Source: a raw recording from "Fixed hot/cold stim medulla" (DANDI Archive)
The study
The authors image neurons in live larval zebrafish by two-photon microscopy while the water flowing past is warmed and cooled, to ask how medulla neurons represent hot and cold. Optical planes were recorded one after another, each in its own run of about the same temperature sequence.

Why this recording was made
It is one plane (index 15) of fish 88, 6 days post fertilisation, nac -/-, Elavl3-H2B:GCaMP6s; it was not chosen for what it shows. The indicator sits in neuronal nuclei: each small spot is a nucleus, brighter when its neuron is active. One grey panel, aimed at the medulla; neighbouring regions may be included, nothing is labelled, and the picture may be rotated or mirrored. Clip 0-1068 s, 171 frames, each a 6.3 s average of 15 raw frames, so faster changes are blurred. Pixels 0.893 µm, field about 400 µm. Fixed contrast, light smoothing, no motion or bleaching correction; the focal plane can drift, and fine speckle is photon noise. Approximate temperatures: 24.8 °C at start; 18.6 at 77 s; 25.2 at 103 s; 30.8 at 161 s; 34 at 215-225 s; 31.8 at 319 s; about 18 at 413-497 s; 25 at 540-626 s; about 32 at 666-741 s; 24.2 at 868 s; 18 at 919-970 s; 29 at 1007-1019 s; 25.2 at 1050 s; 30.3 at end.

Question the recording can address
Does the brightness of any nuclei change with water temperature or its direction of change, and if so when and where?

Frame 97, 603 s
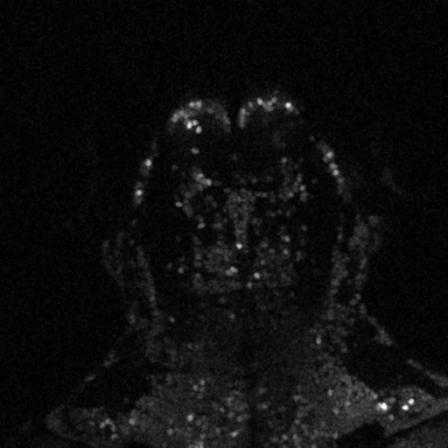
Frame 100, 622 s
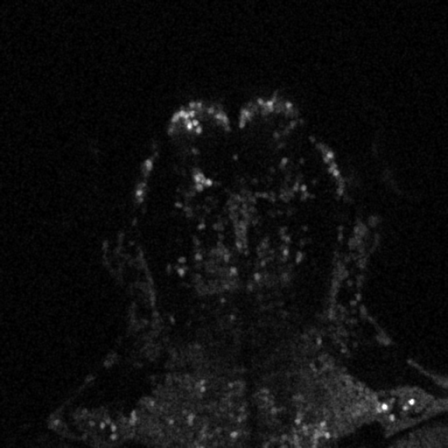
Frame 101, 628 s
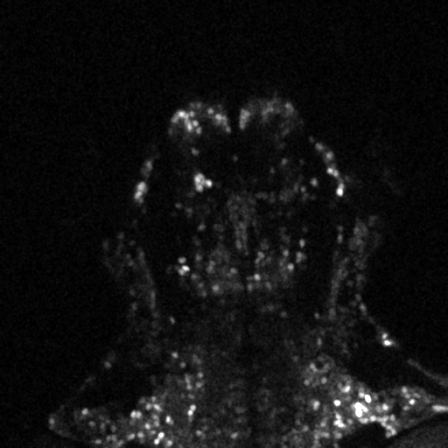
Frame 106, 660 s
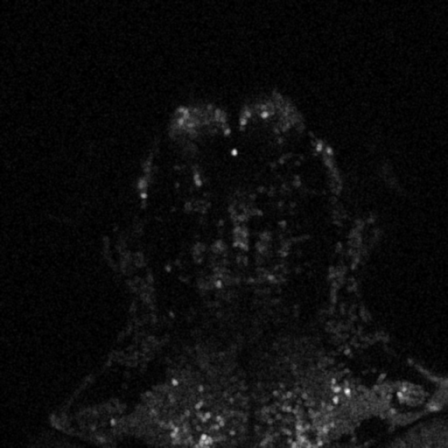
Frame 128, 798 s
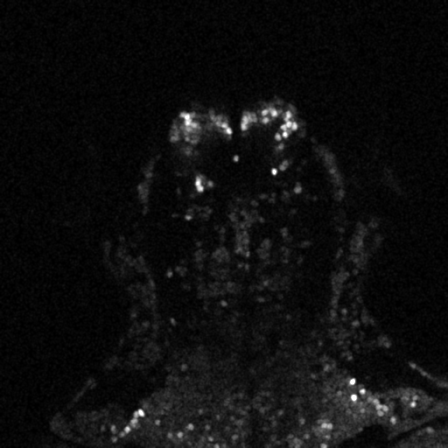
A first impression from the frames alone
The network is in different states at nearly the same 24-25 °C, depending on how it got there. Seen: when about 25 °C was reached by warming from cold (578-622 s), the end group opposite the one-sided cluster and the sparse nuclei beside it are weak or absent. When about 24-25 °C was reached by cooling from heat (823-854 s), end-group nuclei and one sparse nucleus are intense and stay so on the near-plateau, while lateral wide-tissue cells fade. Inference: this could be thermal memory, slow adaptation or a slow cooling signal lasting tens of seconds. The notes treat level and rate but not this hysteresis. The plane clearly differs between the two periods, so the effect could be partly optical.

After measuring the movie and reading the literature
Focus shift confounds apparent temperature memory at 25 °C
In one fish larva's brain the picture at about 25 °C differs after warming and after cooling, but only 17% of the cells seen in the second period are found again in the first because the focus moved, so a brain-wide temperature memory cannot be claimed, although a few cells do respond more during cooling than during warming.

The test this claim needs, the same verified nuclei at a held 25 °C after warming and after cooling, cannot be run in this recording. No frame of the hold after warming shows the cooled plane; the best scores 0.65 against 0.95 within the cooled period.

The brightness contrast is plain: 9 of 9 right end-group nuclei are brighter after cooling (mean 0.42 against 0.09), and one sparse nucleus rises from 0.04 to 0.86. But only 17% of the 90 nuclei seen after cooling are refound after warming, where a split-half control refinds 84%. The layer in view follows the stimulus: its index has a similar time course in 6 of 6 movies from four fish and follows delayed dT/dt better than temperature. Focus therefore has its own hysteresis, which can imitate a neural one. Its physical cause was not tested. Late in the movie, cooling from 29 towards 25 °C gives the 'warmed' picture because the plane is again displaced.

Focus is not everything. In similar planes the right end group at baseline or while warming reads 0.43-0.86 of its cooled level, and the sparse nucleus 0.15-0.70. The strongest difference, frames 84-85, is at a colder temperature, so it speaks for a real dependence on direction. These are mostly ramps, not holds. The left end group and the second sparse nucleus show no consistent difference. The right end group also fades to its baseline value within 45 s of the near-plateau. A linear fit gives dT/dt only 0-3% of unique variance, and temperature more than plane for the end groups.

In the single plane-stable movie, 12 nuclei rise and 10 fall out of 282, against 138 cold-activated. It shows another region, and repeats within it vary. Cooled-against-baseline counts lean upward in 4 of 6 movies, which a mild history effect or slow time trend could give.

The simplest account is a large optical change added to ordinary cooling-sensitive responses that adapt, as mouse lamina I projection neurons do (PMC8374708). A network-wide memory is not supported; one nucleus of two sparse ones keeps a possible history trace.

Could processing have produced it? Averaging 15 raw frames (6.3 s) blurs fast transients and mixes planes during ramps. Single-plane recording without motion correction creates the confound. Fixed display contrast and the excerpt, nearly the whole run, did not. Texture is a proxy for z, and residual offsets of a few µm remain possible. No source paper was found; the record mentions only slight drift.

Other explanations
1. Network-wide thermal memory (two steady states at 25 °C). For: the sparse nucleus stays 0.79-0.94 for about 60 s on the cooled near-plateau, against 0.55 at baseline in a matched plane. Against: the left end group and second sparse nucleus show no consistent matched-plane difference, the right end group relaxes to baseline, and the one plane-stable movie has 12 up and 10 down of 282. Probability 0.05.

2. Temperature level. For: it is the strongest linear term for the end groups and second sparse nucleus (unique R2 0.45-0.69), and the cooled period is up to 0.9 °C colder. Against: right end brightness falls as temperature drops from 25 to 24.3 °C, and frames 84-85 are colder but dimmer. A contributor to general cold preference; as sole cause of this contrast 0.03.

3. Slow adaptation or continuing response to slow cooling (0.02 °C/s). For: decline 0.61 to 0.32 and the matched-plane ramp differences. Against: it does not explain the changed anatomy. Contributor 0.8; sole cause 0.07.

4. Indicator carry-over and ramp transients. Frames 16-17 and 159 follow 18 °C closely, so residual calcium could raise them and hide hysteresis; frames 84-85 may be lowered by active warming. Unresolved.

5. Bleaching or display scaling. Unlikely: the later period is brighter and contrast is fixed.

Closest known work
Nearest, PMC8374708 (opened at keyword passages): mouse lamina I projection neurons under temperature ramps. Same: cooling responses decline at maintained temperature and return towards rest on rewarming. Differs: mouse spinal cord, faster ramps, and responses said to be set mainly by end temperature.

PMC10624821 (opened at keyword passages): fly thermosensory neurons from non-adapting thermometers to fast-adapting rate cells. Differs in animal and timescale.

PMC12151342 (opened; no passages matched, so only the search abstract was used): zebrafish temperature fluctuations with motor feedback; no evidence either way.

PMC8996001 (search abstract only): hypothermia in larval zebrafish; not about direction.

Left as new: only the possible minute-long excess in one zebrafish nucleus, unproven.

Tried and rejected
X-y registration does not restore the anatomy of frames 90-98. Bleaching and saturation. Arrival from above as sufficient: frames 165-168.

A focus control from 58 weakly temperature-sensitive midbrain nuclei failed: it reads 0.93 even at frames 90-98, where the plane is clearly wrong, because dense neighbours fill the 5-px window. It does not count.

Dataset-wide nuclei 1.5x up/down, cooled against best-matched warm frames (mainly fast-warming frames 15-18, 158; match 0.75-0.88): main movie 33/29, then 52/46, 30/123, 6/21, 39/166; no consistent sign. Cooled against the 24.7 °C baseline goes partly against me: more up than down in 4 of 6 movies (26/14 main, 109/22, 85/41, 51/39), fewer in 2 (8/28, 14/68); time order is not controlled. Fish 72 also varies within the warmed epoch (42 up, 2 down) and between cold repeats (41 up, 50 down), so its null is limited. A stricter cut there gave 3 up and 2 down of 318.

